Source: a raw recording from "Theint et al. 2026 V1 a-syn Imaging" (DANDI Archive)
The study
Lewy body dementias involve alpha-synuclein aggregates in cortical neurons and impaired visual perception. The authors inject primary visual cortex (V1) of Thy1-jRGECO1a mice with alpha-synuclein pre-formed fibrils, which seed aggregates, or a control solution, and image the awake mice through a cranial window over the following months, at rest and during drifting gratings.

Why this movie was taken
It is one of many recordings in the collection, made to measure neuronal activity without a visual stimulus. Mouse 342, awake and head-fixed, faces a black screen 3 months after injection; the file does not say which injection it had. Two-photon imaging, upper layers of V1. Left: jRGECO1a fluorescence (shown in grey), brighter when neurons and their processes fire; it does not report aggregates. Right: same field, dF/F against each pixel's 30th percentile in this clip, 0% black to +72% white; faint flickering grain is photon noise. Recorded at 10 Hz, 4 raw frames averaged, so 0.4 s per frame; 59.6 s excerpt of a longer recording. Pixels 1.1 µm. Rigidly aligned; motion in depth remains, bleaching not corrected; brief events are blurred. The view may be rotated or mirrored.

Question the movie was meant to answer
Which cells or processes in this field change brightness spontaneously, how often, and are the changes isolated or shared?

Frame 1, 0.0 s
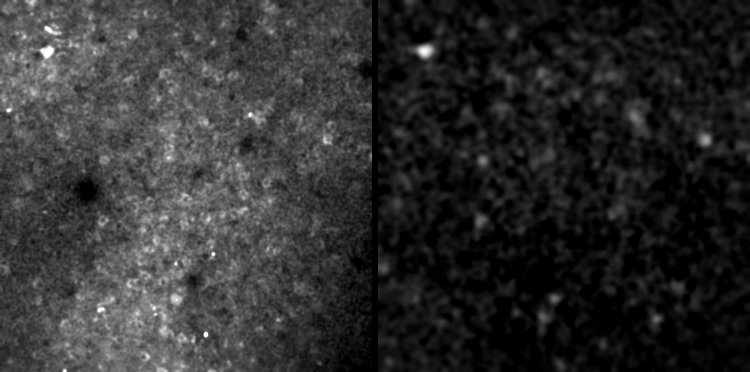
Layer 2/3 neurons of an awake mouse's visual cortex are in a sparse, weakly active state, with only a handful of cells above their own baseline. Thy1 drives jRGECO1a mainly in excitatory neurons (PMC6181368). Many of their somata appear as small rings because the indicator fills the cytoplasm and is largely excluded from the nucleus; the haze between them is neuropil, the packed dendrites and axons. The round dark gaps are probably blood vessels cut across, which lack indicator.

When a neuron fires, calcium enters through voltage-gated channels, binds the indicator and brightens it; extrusion and buffering then restore baseline quickly. In V1 of Thy1-jRGECO1a mice the signal halves in about 0.15 s after a response (PMC6181368), so a brief burst can lose most of its signal between two frames 0.4 s apart. Without a grating, activity should reflect recurrent input and arousal. The recording asks whether such events stay private to single cells or are shared, a balance that seeded alpha-synuclein might alter, though this mouse's injection is unknown.

In dF/F, several modest spots coincide with ringed somata, consistent with recent firing in scattered cells, while the neuropil shows no strong common rise. The strongest signal sits on an intensely bright, irregular body. It could be an indicator-filled, unhealthy cell or autofluorescent material shifting in depth, so one frame cannot establish that it is firing.

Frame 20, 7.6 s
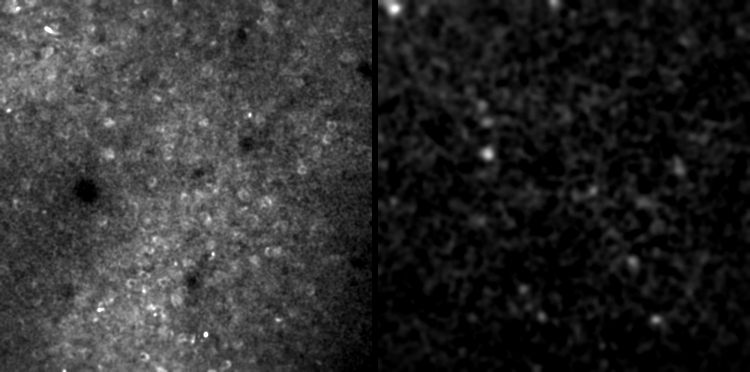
Individual neurons fire in brief, scattered bouts, and the active set changes from second to second. The strongest soma at 5.2 s, beside a persistent bright speck, has lost most of its signal by 6.0 s and is at baseline by 6.4 s, as expected when calcium is cleared after a short burst. By 7.6 s the brightest signals sit on other cells, one above and beside the large vessel and one at the field's edge.

Sharing peaks at 5.6 s, when about 15 separated somata are up together, most of them in the upper half and three beyond the dF/F scale, while the neuropil lifts by less than 10%. Cell outlines hardly change, so a near-coincident burst under brief common input or arousal is plausible, though one episode may be coincidence. By 6.4 s almost the whole field is quiet.

The irregular bright body I called possibly unhealthy stayed strong at 0.4 s and faded to a dim body by 1.2 s while its elongated bright neighbour and the other cell outlines held steady, so it was more likely a neuron in a calcium transient.

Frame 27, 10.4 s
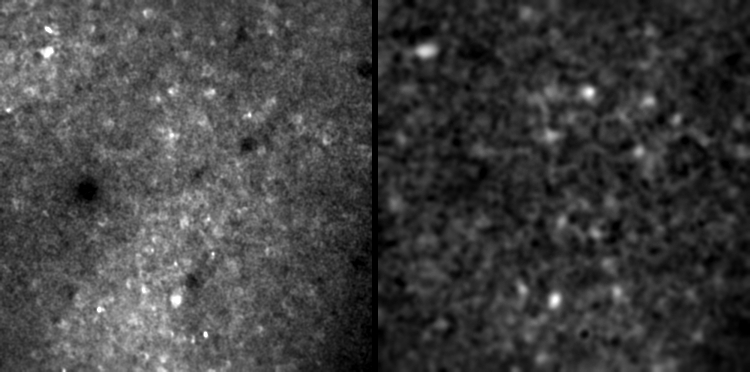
Neurons mostly fire alone, then at 10.4 s the field seems to brighten together, though that last change is probably partly movement. The clearest private event is a ringed soma right of centre: faint at 8.4 s, it exceeds the dF/F scale at 8.8 s and is back near baseline by 9.6 s. Its dark nucleus stays visible at the peak, so this is very likely cytoplasmic calcium from a brief burst. The soma above the large vessel brightens, dips and recovers by 8.4 s, possibly two short bouts.

At 10.4 s several separated cells and the neuropil between them rise within 0.4 s. Arousal or body movement could recruit such shared input, but many somatic rings blur or vanish, so the tissue probably shifted. Some new bright spots may therefore be cells entering the plane. The irregular body's neighbourhood began brightening by 9.6 s, while rings were still sharp and its elongated neighbour keeps its shape throughout, so a renewed transient there is plausible.

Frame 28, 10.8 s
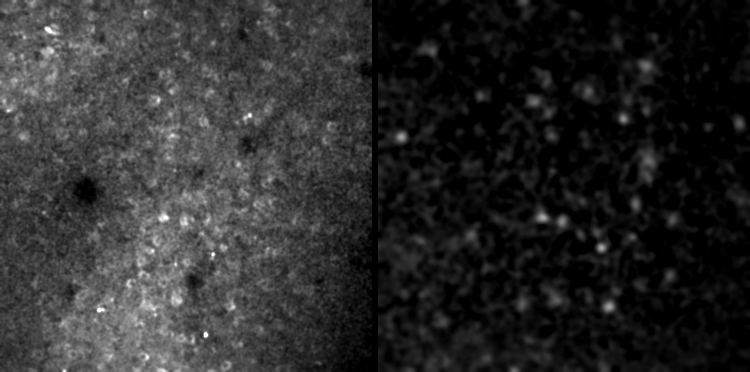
The field-wide brightening collapses within 0.4 s, which both a shared burst and tissue movement could produce. The neuropil falls from about 13% above baseline to 3%, but calcium signals in these mice clear that fast: in another recording of this mouse, neuropil lifts during gratings drop from 14% to 2% in one such step. The brightest soma, near the lower small vessel, falls from a strong to a modest signal, an ordinary loss for this indicator, and the irregular body dims at the same moment, so its second transient remains plausible. Movement is still involved, because somatic outlines change more than usual into and out of 10.4 s and do not return to their earlier pattern; the plane has probably settled slightly elsewhere in depth. The mouse may have moved, though no behaviour is shown.

A few separated ringed somata are now modestly raised. One of a neighbouring pair in the centre was already up at 10.4 s, making it the best candidate for real firing; its partner and two cells below are newly bright. A movement-linked arousal change could recruit them, but they remain a small minority, without a neuropil-wide rise.

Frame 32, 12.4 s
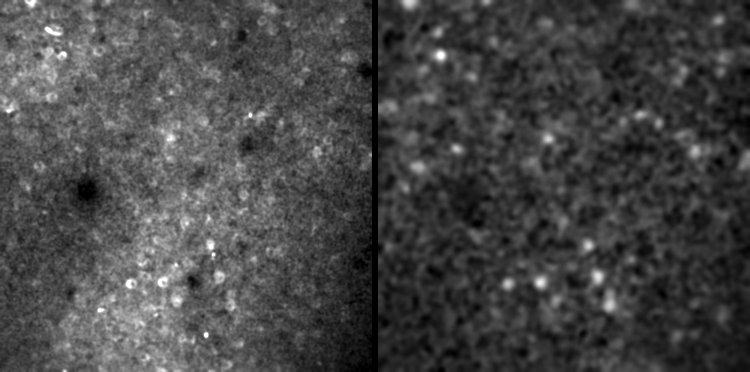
Single-neuron firing continues, then by 12.4 s the field rises together more convincingly than at 10.4 s. The clearest private event is in the soma below and to the right of the lower small vessel: already modestly raised at 10.8 s, it climbs to a peak around 11.6–12.0 s and is falling by 12.4 s. This fits calcium accumulating over a train of spikes, and makes it a better firing candidate than the central pair I favoured, which fades within 0.4 s.

Other cells join in turn, including one in the upper centre and one beside the lower vessel, both strongest at 12.0 s. At 12.4 s a different group of ringed somata around that vessel is bright, while the neuropil lifts across the field.

Rings stay sharp and the large vessel stays dark, so shared synaptic input, perhaps from arousal, is plausible. However, the elongated body lengthens and new rings appear near it, so a depth shift probably contributes.

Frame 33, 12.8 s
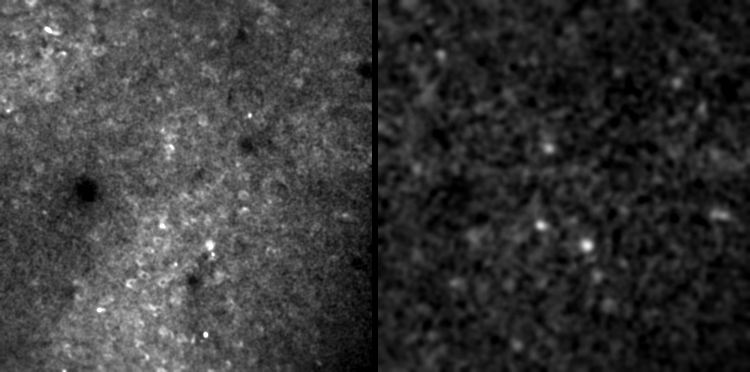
The neurons that rose together at 12.4 s are already losing their signal: many fall by about half within 0.4 s, and the neuropil lift shrinks from about 16% to 10%. That pace matches ordinary calcium clearance with this fast indicator, so brief shared synaptic input stays plausible. The tissue is moving as well. Around the lower vessel, well-formed somatic rings become dim or partial, and the elongated bright body shortens again, while other bright landmarks hold their positions, so the movement is probably in depth rather than sideways. Shared firing and movement cannot be separated here.

The soma just above and to the right of that vessel does the opposite: already raised at 12.4 s, it brightens and looks more filled. Continued spiking is a good explanation, although the plane may also have moved closer to its centre. A compact soma to its upper left is newly bright, and in the upper centre the signal passes to an adjacent spot just below. Both could be new firing or cells entering the plane; only persistence with the plane stable would tell.

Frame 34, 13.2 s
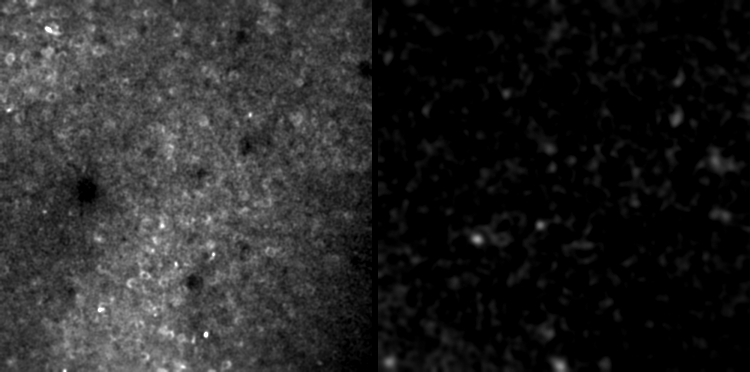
The shared signal ends: the neuropil drops from about 10% above baseline to baseline or just below across nearly the whole field within 0.4 s. The end of shared synaptic input, with fast calcium clearance, would do this. Many somatic rings look sharper, partly because the haze around them has dimmed, and some movement in depth may contribute.

The soma above and to the right of the lower vessel, for which I favoured continued spiking, falls from strong to faint in this one step. This is a rapid loss, but within reach of the indicator, so a burst ending with the shared signal is plausible; a change of plane could have added to it. Its compact neighbour to the upper left stays raised but dimmer, which fits decay after firing, and the upper-centre spot falls to a faint residue.

A separate compact soma, below and to the right of the large vessel, is now the clearest signal, with a few others at the field's lower edge. With the neuropil low, these look like private bursts, though entry into the plane remains possible.

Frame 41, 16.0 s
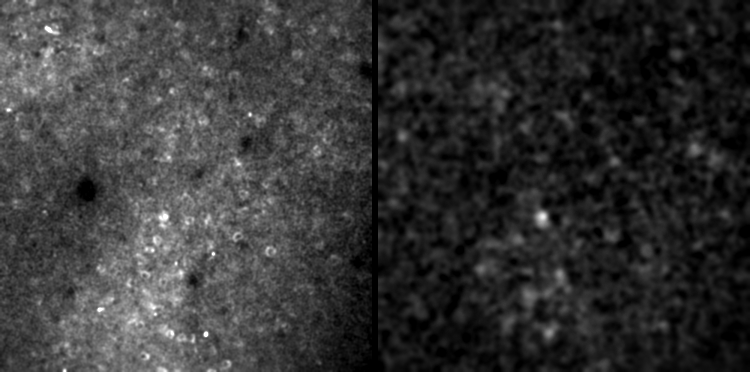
Single neurons keep firing in short, mostly private bouts. The soma below and to the right of the large vessel stays raised at 13.6 s and is gone by 14.0 s, supporting the private burst suggested earlier. A soma near the lower edge, left of a steady bright speck, is raised repeatedly from 13.6 s to 16.0 s, strongest near 13.6 and 15.2 s. Its recurrence through changing focus suggests repeated firing.

At 14.4 s three separated somata brighten strongly as the neuropil rises modestly; by 14.8 s about a dozen others are weakly up with them, and the three are near baseline by 15.2 s. The elongated body keeps its shape, so brief shared input is plausible, but still unproven.

By 16.0 s the neuropil lifts again across the field, slightly more in its lower half, and a filled soma in the lower centre becomes strongest. It lies just above the compact spot that recurred until 15.6 s, so it is probably a neighbour. New rings appear and old bright spots vanish, so a depth shift probably contributes to both changes.

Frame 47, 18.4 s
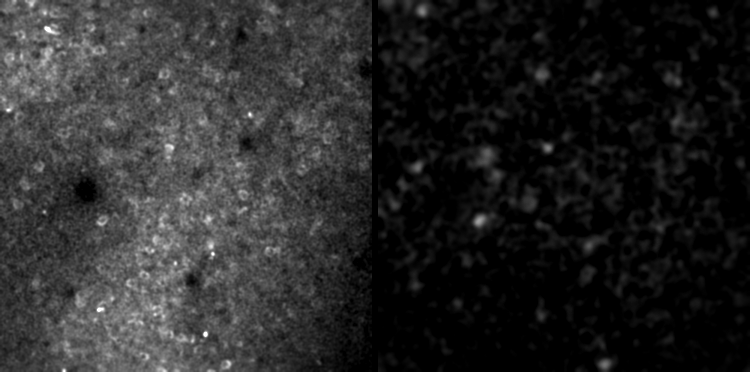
Single neurons keep firing in overlapping bouts while the shared neuropil signal drains away. The neuropil spreads and lifts across much of the field at 16.4–16.8 s, then falls unevenly over about 1.6 s to near baseline. Cell outlines change little from step to step during this fall, so waning shared input is plausible. However, rings sharpen around the large vessel while others fade near the lower edge, so slow drift in depth may contribute.

The filled lower-centre soma loses more than half its signal by 16.4 s, an ordinary decay after a brief burst. A ringed soma on the right stays raised from 16.0 to 17.2 s, consistent with sustained firing. The lower-edge soma left of the steady speck peaks again at 17.6 s, weakens at 18.0 s and is gone by 18.4 s, strengthening the case for repeated bursts.

A ringed soma below and to the right of the large vessel is bright at 18.0–18.4 s. It lies about 20 µm above the compact neuron that was active near 13.2 s, so these are two different cells. A cell above and to the vessel's left overlaps it, but few others join them.

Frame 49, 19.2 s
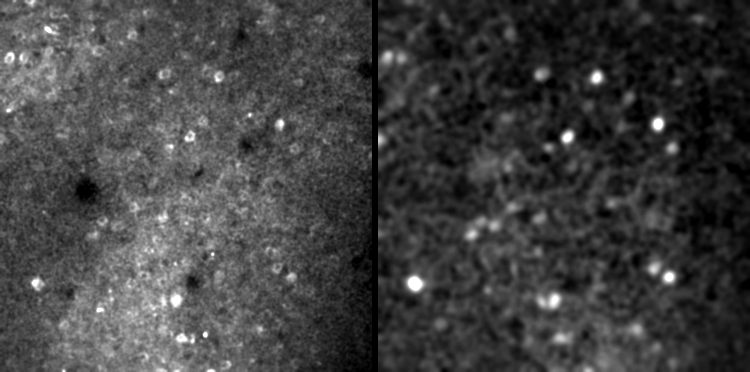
After a moment at 18.8 s when only a soma near the right edge is clearly up, about half a dozen widely separated neurons brighten strongly within 0.4 s, with many weaker ones, and the neuropil between them lifts across most of the field. Near-simultaneous firing under shared input, perhaps with arousal, would do this, since the indicator can rise that fast. However, the plane has clearly changed too: several rings right of centre disappear, new ones appear, and one of two adjacent bright specks above the lower vessel is lost. The strongest somata, such as those far left below the large vessel and just below the lower vessel, look largely filled. The far-left one had no distinct ring there before, so movement probably brought some of them into view, but the one below the lower vessel had already fired at this spot near 12.0 s.

The ringed soma below and to the right of the large vessel had already dimmed to a modest residue at 18.8 s, as expected when calcium is cleared after a burst. It is now up again, and its neighbours are raised as well.

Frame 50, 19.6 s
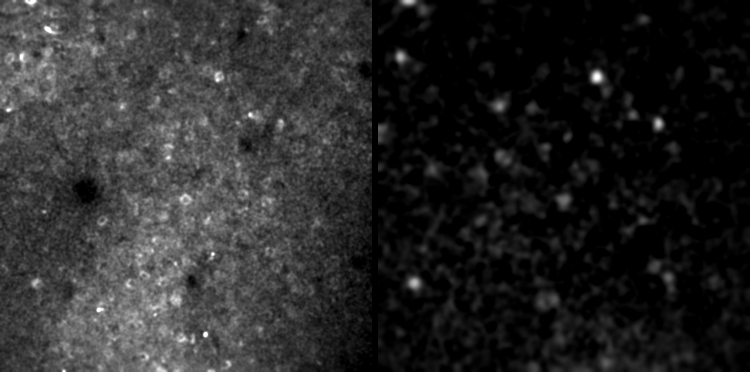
The near-synchronous episode ends within 0.4 s, as calcium clears from most of the active neurons and the neuropil returns from about 13% to near baseline. Most bright somata fall to about a fifth to two fifths of their peak, the ordinary loss for this indicator over one frame, so a brief shared burst remains plausible. The ringed soma in the upper centre and the soma just below the lower vessel both drop to faint or modest remnants. Cell outlines are still changing, with new rings sharpening, including one in the centre of the field, so depth motion still contributes, and the rise at 19.2 s cannot be credited to firing alone.

The cells do not all behave alike. The soma highest among the bright group stays strong, making it the best candidate for continued firing. The one to its lower right and the far-left soma below the large vessel dim but keep a clear signal, as partly cleared calcium would. Several real, near-coincident bursts therefore probably occurred, with movement exaggerating some of them.

The central ring's modest rise probably reflects its entry into focus.

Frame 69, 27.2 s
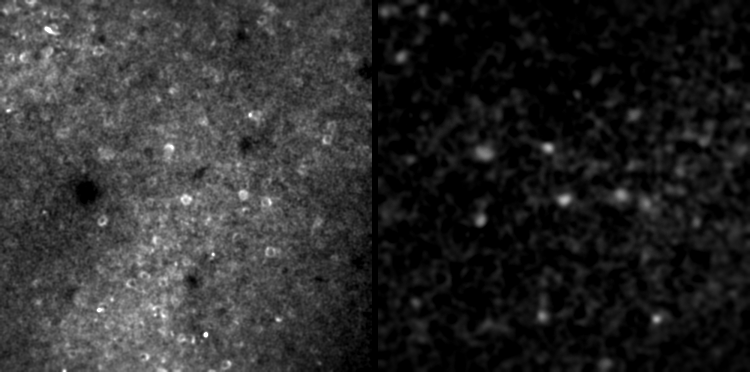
Shared activity goes quiet, but isolated neurons still fire strongly, and small groups follow. The neuropil sits at or below baseline across nearly the whole field at 20.0–20.8 s. Single somata then stand out against it: one near the upper right at 20.8 s, one on the right at 22.4 s, and the ringed soma in the upper centre at 23.6 s. Each peaks near the top of the dF/F scale and is largely gone within about 0.8 s, so these are among the clearest private bursts so far.

At 24.8 s two somata beside the lower vessel, one above its right side and one below its left, reach the top of the scale while most neighbours and the neuropil stay near baseline. Both are gone by 26.0 s. The lower one lies where a soma dimmed after 19.2 s, which supports real firing there.

A ringed soma on the right climbs from 25.2 s and, with a tight cluster of neighbours, is brightest at 26.0 s; the cluster has largely faded by 27.2 s, when several separated rings across the centre rise together. Local shared input is plausible, but depth drift may have brought some into view. The central ring, already in focus at 19.6 s, is a better firing candidate, and the ringed soma below and right of the large vessel is raised again.

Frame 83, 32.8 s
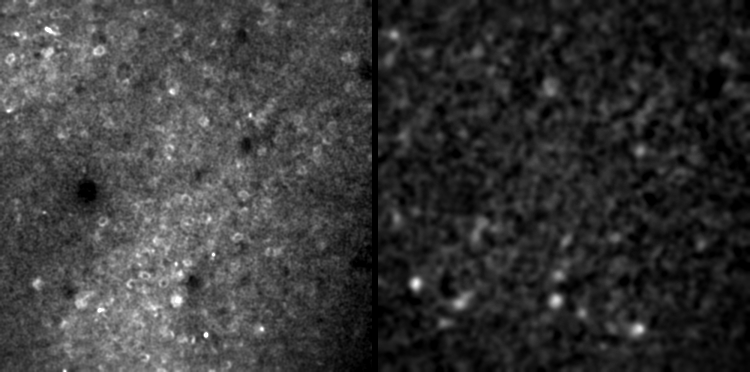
Small, changing sets of neurons fire in turn, pass through a near-silent moment at 30.0 s, and then fire again before the neuropil jumps at the end. Most of the central group is down by 28.0 s, while one upper-centre soma is bright again from 28.0 to 28.8 s, favouring its own firing. A soma near the right edge exceeds the dF/F scale at 28.0 s, falls to a third within 0.4 s, peaks again at 32.0 s and falls as fast, probably two separate bursts. At 28.8 s two cells above the large vessel and a pair on the right are up together, and at 29.2 s activity sits almost entirely in the upper half of the field.

The neuropil fluctuates weakly from 30.4 s, dips again at 32.4 s and then rises to about 10% in one step at 32.8 s, when the strongest somata lie in the lower part. Cell outlines and the elongated body hardly change in that step, so shared input is plausible. The far-left soma and the one below the lower vessel brightened together at 19.2 s too; they may share input, although a returning depth could also reveal both. The soma below the vessel was already raised at 30.8 and 32.4 s and bright without its far-left partner at 24.8 s, making its own repeated firing more credible.

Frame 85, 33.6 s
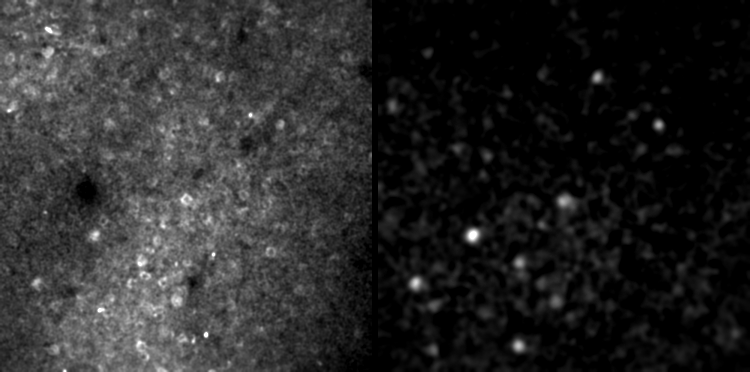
Three separated neurons fire strongly while the shared neuropil signal falls, so these bursts look more cell-specific than driven by a field-wide input. By 33.2 s the far-left soma and the one below the lower vessel have climbed to or beyond the top of the dF/F scale, joined by the compact soma just beneath the ring below and to the right of the large vessel, the cell that was active near 13.2 s. Most landmarks and somatic rings are little changed at that moment. This supports firing rather than the mere return of an earlier depth, though the first two may share some local input.

By 33.6 s some upper-left rings have blurred and a bright speck in the upper centre is lost, but outlines change no more than usual in this step, so any drift in depth is gradual. The soma beneath the large vessel stays saturated, the far-left one keeps half its signal, and the soma below the lower vessel falls to less than half; all are ordinary courses for bursts at different stages of clearance. New signals in the upper centre, right and mid-field could be firing or entry into focus; the lower-edge soma, already rising at 33.2 s, is a better firing candidate.

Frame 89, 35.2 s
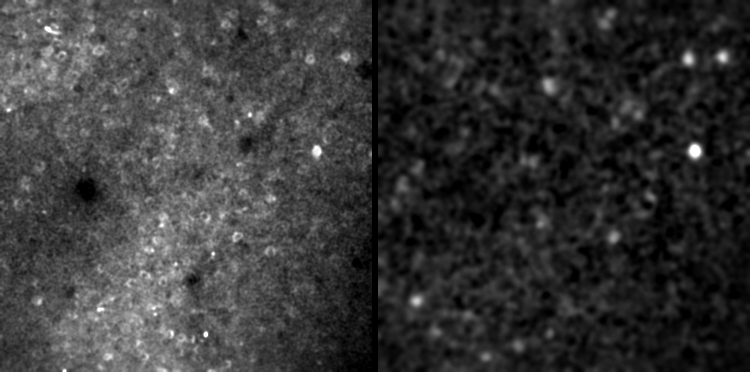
Two residual bursts clear, the network goes briefly quiet, and then a strong soma burst on the right coincides with a field-wide neuropil rise. The soma beneath the large vessel dims at 34.0 s and is nearly gone by 34.4 s, a gradual loss that supports real firing. Of the uncertain signals at 33.6 s, the right and mid-field ones fade in the same stepwise way, while the upper-centre one largely vanishes at once. A soma above the large vessel is raised from 34.0 s and is the strongest cell by 34.4 s, when little else is active.

The neuropil then lifts by 34.8 s and rises further at 35.2 s, so shared input is plausible. Two somata near the upper right corner join, the outer one first. The brightest soma was already a faint ring at 34.8 s, making a strong burst likelier than entry into focus, although its filled look could include a small depth shift. The elongated body changes shape and new rings appear by 35.2 s, so movement may contribute to other new signals. The far-left bright cell is now a neighbour just below the earlier one.

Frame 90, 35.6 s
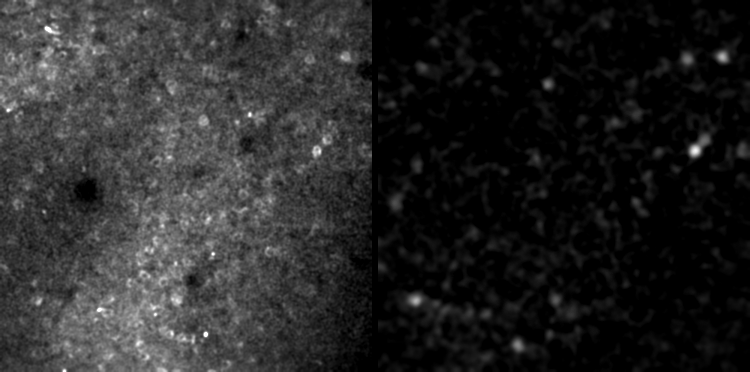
The shared neuropil signal falls from about 9% to near baseline within 0.4 s, while several strongly raised neurons keep a clear remnant. Cell outlines hardly change in this step, so calcium clearing after brief shared input explains the neuropil loss better than another change of plane. An upper-centre soma that looked compact and bright now shows as a ring, and a raised soma in the lower centre is back at baseline, both as expected when bursts end. The plane did change a step earlier, as the neuropil rose, so how much of the lift at 35.2 s was firing remains uncertain.

The strongest soma on the right dims but stays bright, and now shows a dark nucleus. That fits calcium clearing after a real burst. A ringed neighbour just above and to its right becomes clearly visible with a modest signal, which could be entry into focus or local co-firing.

Of the two somata near the upper right corner, the outer one holds while the inner one fades by half. The far-left cell also keeps most of its signal, so these bursts probably outlasted the shared input.

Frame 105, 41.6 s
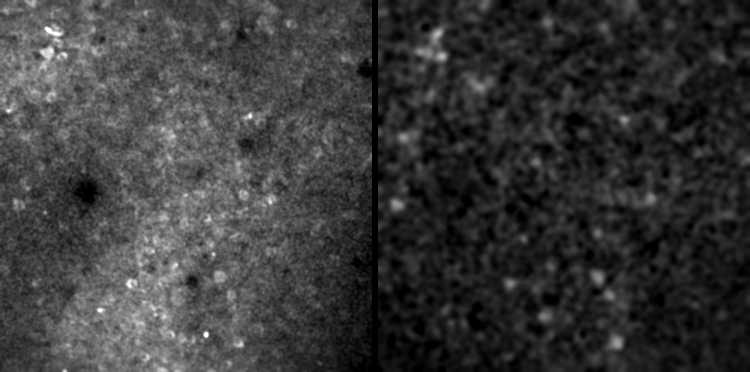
Different neurons take turns firing, the network falls almost silent by 40.8 s, and then the whole field lifts at 41.6 s. The strong soma on the right has lost its signal by 36.8 s, as a cleared burst would. Its ringed neighbour, already visible at 35.6 s, brightens at 37.6 s and is down by 38.4 s. This delayed rise favours its own firing over the entry into focus I considered earlier. At 38.4 s a soma in the upper centre and one left of the steady lower-edge speck brighten while the neuropil stays low. Both are near baseline by 39.6 s, so these are probably private bursts.

At 41.6 s the neuropil rises everywhere, but most somatic rings blur, others appear beside the lower vessel and the elongated body thickens, a larger change of outlines than at almost any other moment. Shared input or arousal is possible, though movement in depth probably explains part of it. The irregular body brightens modestly again, as around 10.4 s. These later rises coincide with plane changes, but its first and strongest signal came with stable outlines, so it is still best read as an active neuron.

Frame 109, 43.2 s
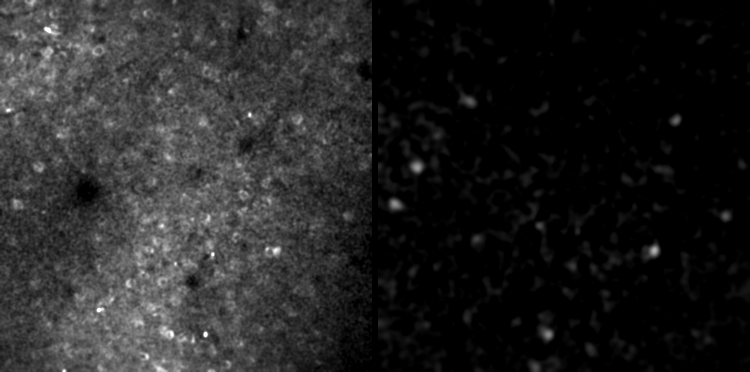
Several separated neurons fire in an overlapping sequence while the neuropil stays raised, and the shared signal then collapses. A soma near the right edge is strong at 42.0 s and fades over about 1.2 s. Another, above the lower vessel, rises at 42.0 s, peaks at 42.4 s and is gone by 43.2 s. Both time courses fit bursts followed by calcium clearance. The ringed cell left of the large vessel, raised since 41.6 s, climbs until 42.8 s, consistent with sustained spiking. Two cells above it then join, leaving about half a dozen clearly raised across the field.

The neuropil stays 6–7% above baseline through 42.8 s, long after a single burst would have cleared, so sustained shared input or arousal may contribute. However, cell outlines keep changing at every step from 41.6 to 43.2 s, so the tissue is still moving in depth and the two cannot be separated. By 43.2 s the neuropil drops below baseline in one step and the elongated body changes shape again. Most active cells nevertheless keep dimmer remnants, supporting real firing; the ringed soma on the right, newly bright at 42.8 s, now stands out most.

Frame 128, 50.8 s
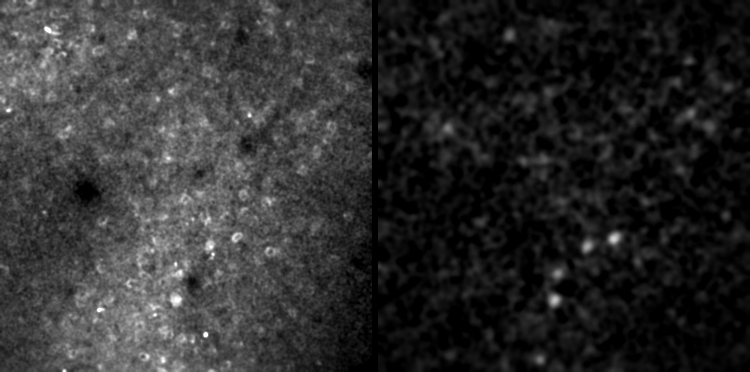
Neurons swap the active role through small, changing groups, with one near-complete silence between them. By 44.4 s almost all the cells active at 43.2 s have faded, and two somata near the right edge dominate instead. From 45.2 to 46.0 s nearly every soma and the neuropil sit below baseline, the neuropil by about 7–10% across most of the field. Cell outlines are as stable here as anywhere, so withdrawal of shared input is a better explanation than a depth change. The neuropil recovers by 46.4–46.8 s, when two somata on the right fire strongly with several weaker ones.

Three separated somata fire at 48.4 s, and different ones at 49.6 s. The ringed soma above and to the right of the lower vessel is bright at 48.4 s, near baseline at 49.6 s and bright again at 50.8 s, probably two bursts. The lower-edge soma left of the steady speck is raised at 43.2 s, absent at 45.6 s and raised again from 46.4 to 48.4 s, adding to its record of repeated firing.

At 50.8 s four somata around the lower vessel are up together without a strong neuropil rise. This fits local shared input, though the filled one could be partly a plane effect.

